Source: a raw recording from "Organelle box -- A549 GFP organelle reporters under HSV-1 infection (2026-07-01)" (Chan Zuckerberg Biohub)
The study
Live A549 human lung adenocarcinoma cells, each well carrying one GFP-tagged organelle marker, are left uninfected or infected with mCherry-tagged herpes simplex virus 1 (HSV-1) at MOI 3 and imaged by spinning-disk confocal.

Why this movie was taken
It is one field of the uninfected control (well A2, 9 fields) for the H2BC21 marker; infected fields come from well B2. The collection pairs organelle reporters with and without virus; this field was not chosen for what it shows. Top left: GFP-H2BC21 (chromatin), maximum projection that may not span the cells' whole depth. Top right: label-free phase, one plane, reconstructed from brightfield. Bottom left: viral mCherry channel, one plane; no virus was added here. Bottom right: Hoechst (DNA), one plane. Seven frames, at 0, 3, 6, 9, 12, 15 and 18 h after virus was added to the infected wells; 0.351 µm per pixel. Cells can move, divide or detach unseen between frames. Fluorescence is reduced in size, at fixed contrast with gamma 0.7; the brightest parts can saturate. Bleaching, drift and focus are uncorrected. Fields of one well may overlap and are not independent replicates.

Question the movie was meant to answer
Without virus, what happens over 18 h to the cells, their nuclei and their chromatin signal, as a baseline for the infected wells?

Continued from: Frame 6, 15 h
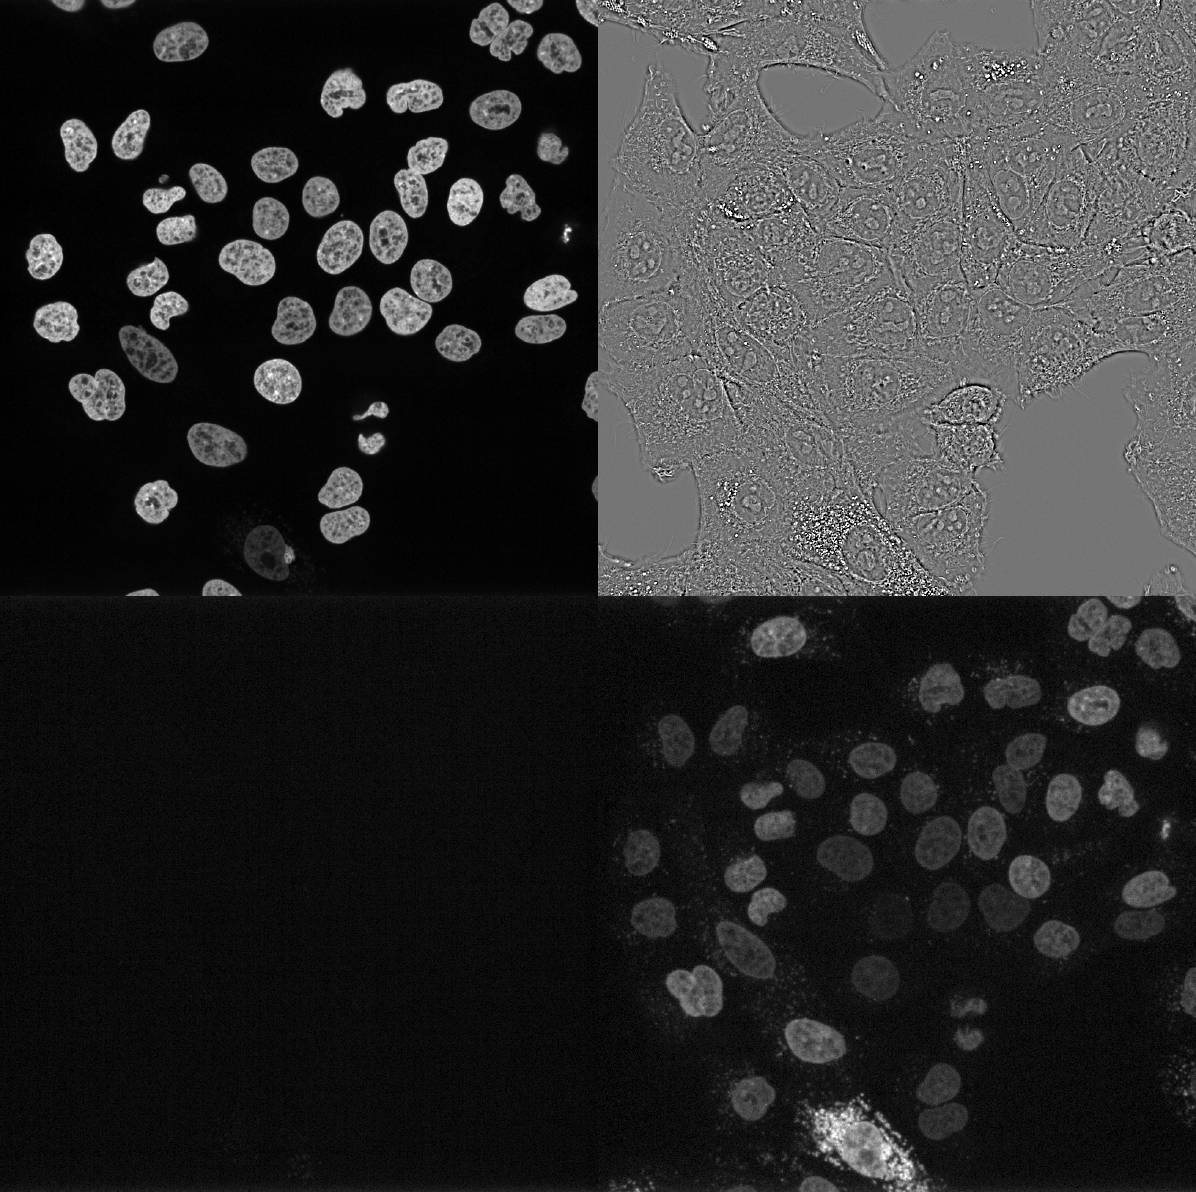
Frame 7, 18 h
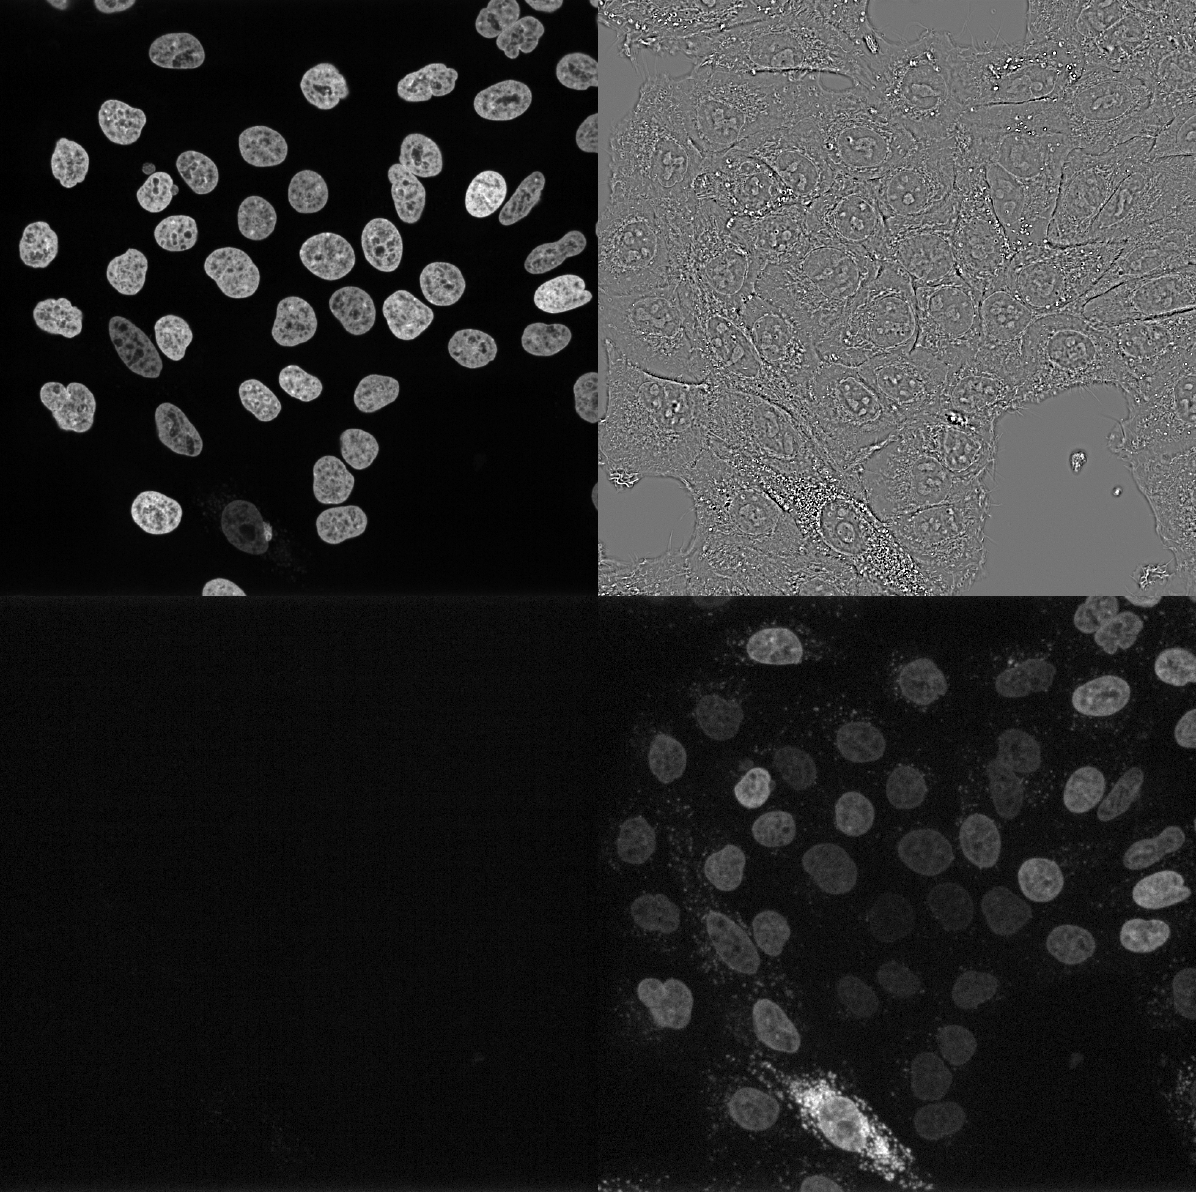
The division burst has subsided: no clear metaphase or anaphase figure remains, and recently divided cells are back in interphase. The two dense daughters have spread and now carry larger, smooth nuclei with fine chromatin. The thin tail is gone, so any bridge resolved without visible nuclear fragmentation. In the central island, one large, coarsely textured nucleus has become two smaller ones, each with half its already low Hoechst, from an unseen division. The rounded cell at the right edge has also gone. A new dumbbell-shaped nucleus in its place is probably one daughter, with the other perhaps at the field edge; the slender nucleus above it was already there as an irregular daughter.

Two small chromatin bodies now flank one of the daughters of the satellite-bearing cell, probably chromatin left out of the nucleus by that division. Its Hoechst has risen to about twice its sister's, although the two started alike, so dye level can diverge within one cell cycle. Cells have closed a gap near the top by spreading or migrating. The granular cell persists. Small bodies in the open gap may be detached debris; one glows faintly in all fluorescence channels, suggesting autofluorescence rather than virus.

Without virus, the baseline is therefore growth and transient condensation, with chromatin returning to an interphase texture and only occasional abnormal nuclei.

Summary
These A549 cells grow as a cohesive epithelial sheet while GFP-H2BC21 follows their chromatin through the cell cycle. At 0 h a looser island, with one probable mitotic cell, held about 30 nuclei. By 18 h there were just over 50, including those cut by the field edge, and cells had spread or migrated to close much of the open space. Chromosomes packed visibly before division. Beaded nuclei and telophase masses appeared at 9 h, followed by a probable metaphase plate at 12 h. The largest burst, about seven divisions, fell between 12 and 15 h, with another probable plate at the right edge at 15 h. By 18 h no clear mitotic figure remained, and the dense daughters had unfolded their chromatin and enlarged their nuclei. Most divisions were captured as before-and-after states with matched daughter nuclei, so anaphase timing is unresolved. A few nuclei stayed lobed or kept micronuclei, and one twisted nucleus seen at 9 h has an uncertain fate. One large granular cell persisted without visibly dividing.

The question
Without virus, the cells kept dividing and filling space, and most nuclei kept finely textured chromatin around clear nucleolar holes. Condensation and bead-like, partly peripheral chromatin appeared transiently before mitosis (9 and 12 h), then gave way to daughter nuclei (12–18 h). About 20 divisions can be inferred, enough to explain most of the rise in nuclei; the count fits a doubling time near one day, although movement across the field edges contributes. Median H2B brightness changed little (about 10% lower at 18 h), but median Hoechst fell by more than half, probably through dye dilution, efflux or bleaching, so falling Hoechst alone is not a sign of infection. I saw no widespread death, progressive chromatin margination or convincing viral signal. In an infected field of the same collection, by contrast, cells round up and H2B collapses into thin rims around emptied nuclear interiors by 12–18 h; prophase beads differ in being brief and in filling the interior too. The movie answers clearly for the overall pattern (compare 0, 9, 15 and 18 h) but only partly for rates, individual fates and absolute H2B brightness, because it is one field sampled every 3 h without focus or bleaching correction.

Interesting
1. Hoechst is both inherited and changeable. Several central-island cells stay low from 0 to 18 h and daughters split the parent's dye (6 and 18 h). Yet one undivided, notched nucleus near the right edge rises about sixfold in total Hoechst from 9 to 18 h while its H2B rises less than twofold, and sisters beside the satellite diverge twofold. A fluctuating uptake or efflux state, perhaps through ABCG2, fits better than a fixed one; in A549, dye-effluxing cells are known to be a dynamic fraction whose size follows ABCG2 (PMC5113006). Confidence is high for the change and low for the cause, since the single plane and focus also matter. Blocking ABCG2 with Ko143 while tracking lineages would test it.

2. The granular cell keeps dim H2B, large nucleoli, Hoechst-filled granules and a bright H2B patch beside its nucleus. It may be senescent, with Hoechst trapped in lysosomes and chromatin outside the main nucleus. Low reporter expression could explain the dimness. Confidence is low. LysoTracker, EdU, senescence-associated β-galactosidase and lamin staining would help.

3. The satellite body persists from 0 h, and small bodies remain after its neighbour's apparent division (15–18 h). This suggests a micronucleus that is inherited or re-formed. Confidence is moderate. Imaging every few minutes with centromere, lamin and cGAS markers would distinguish these and show any rupture.

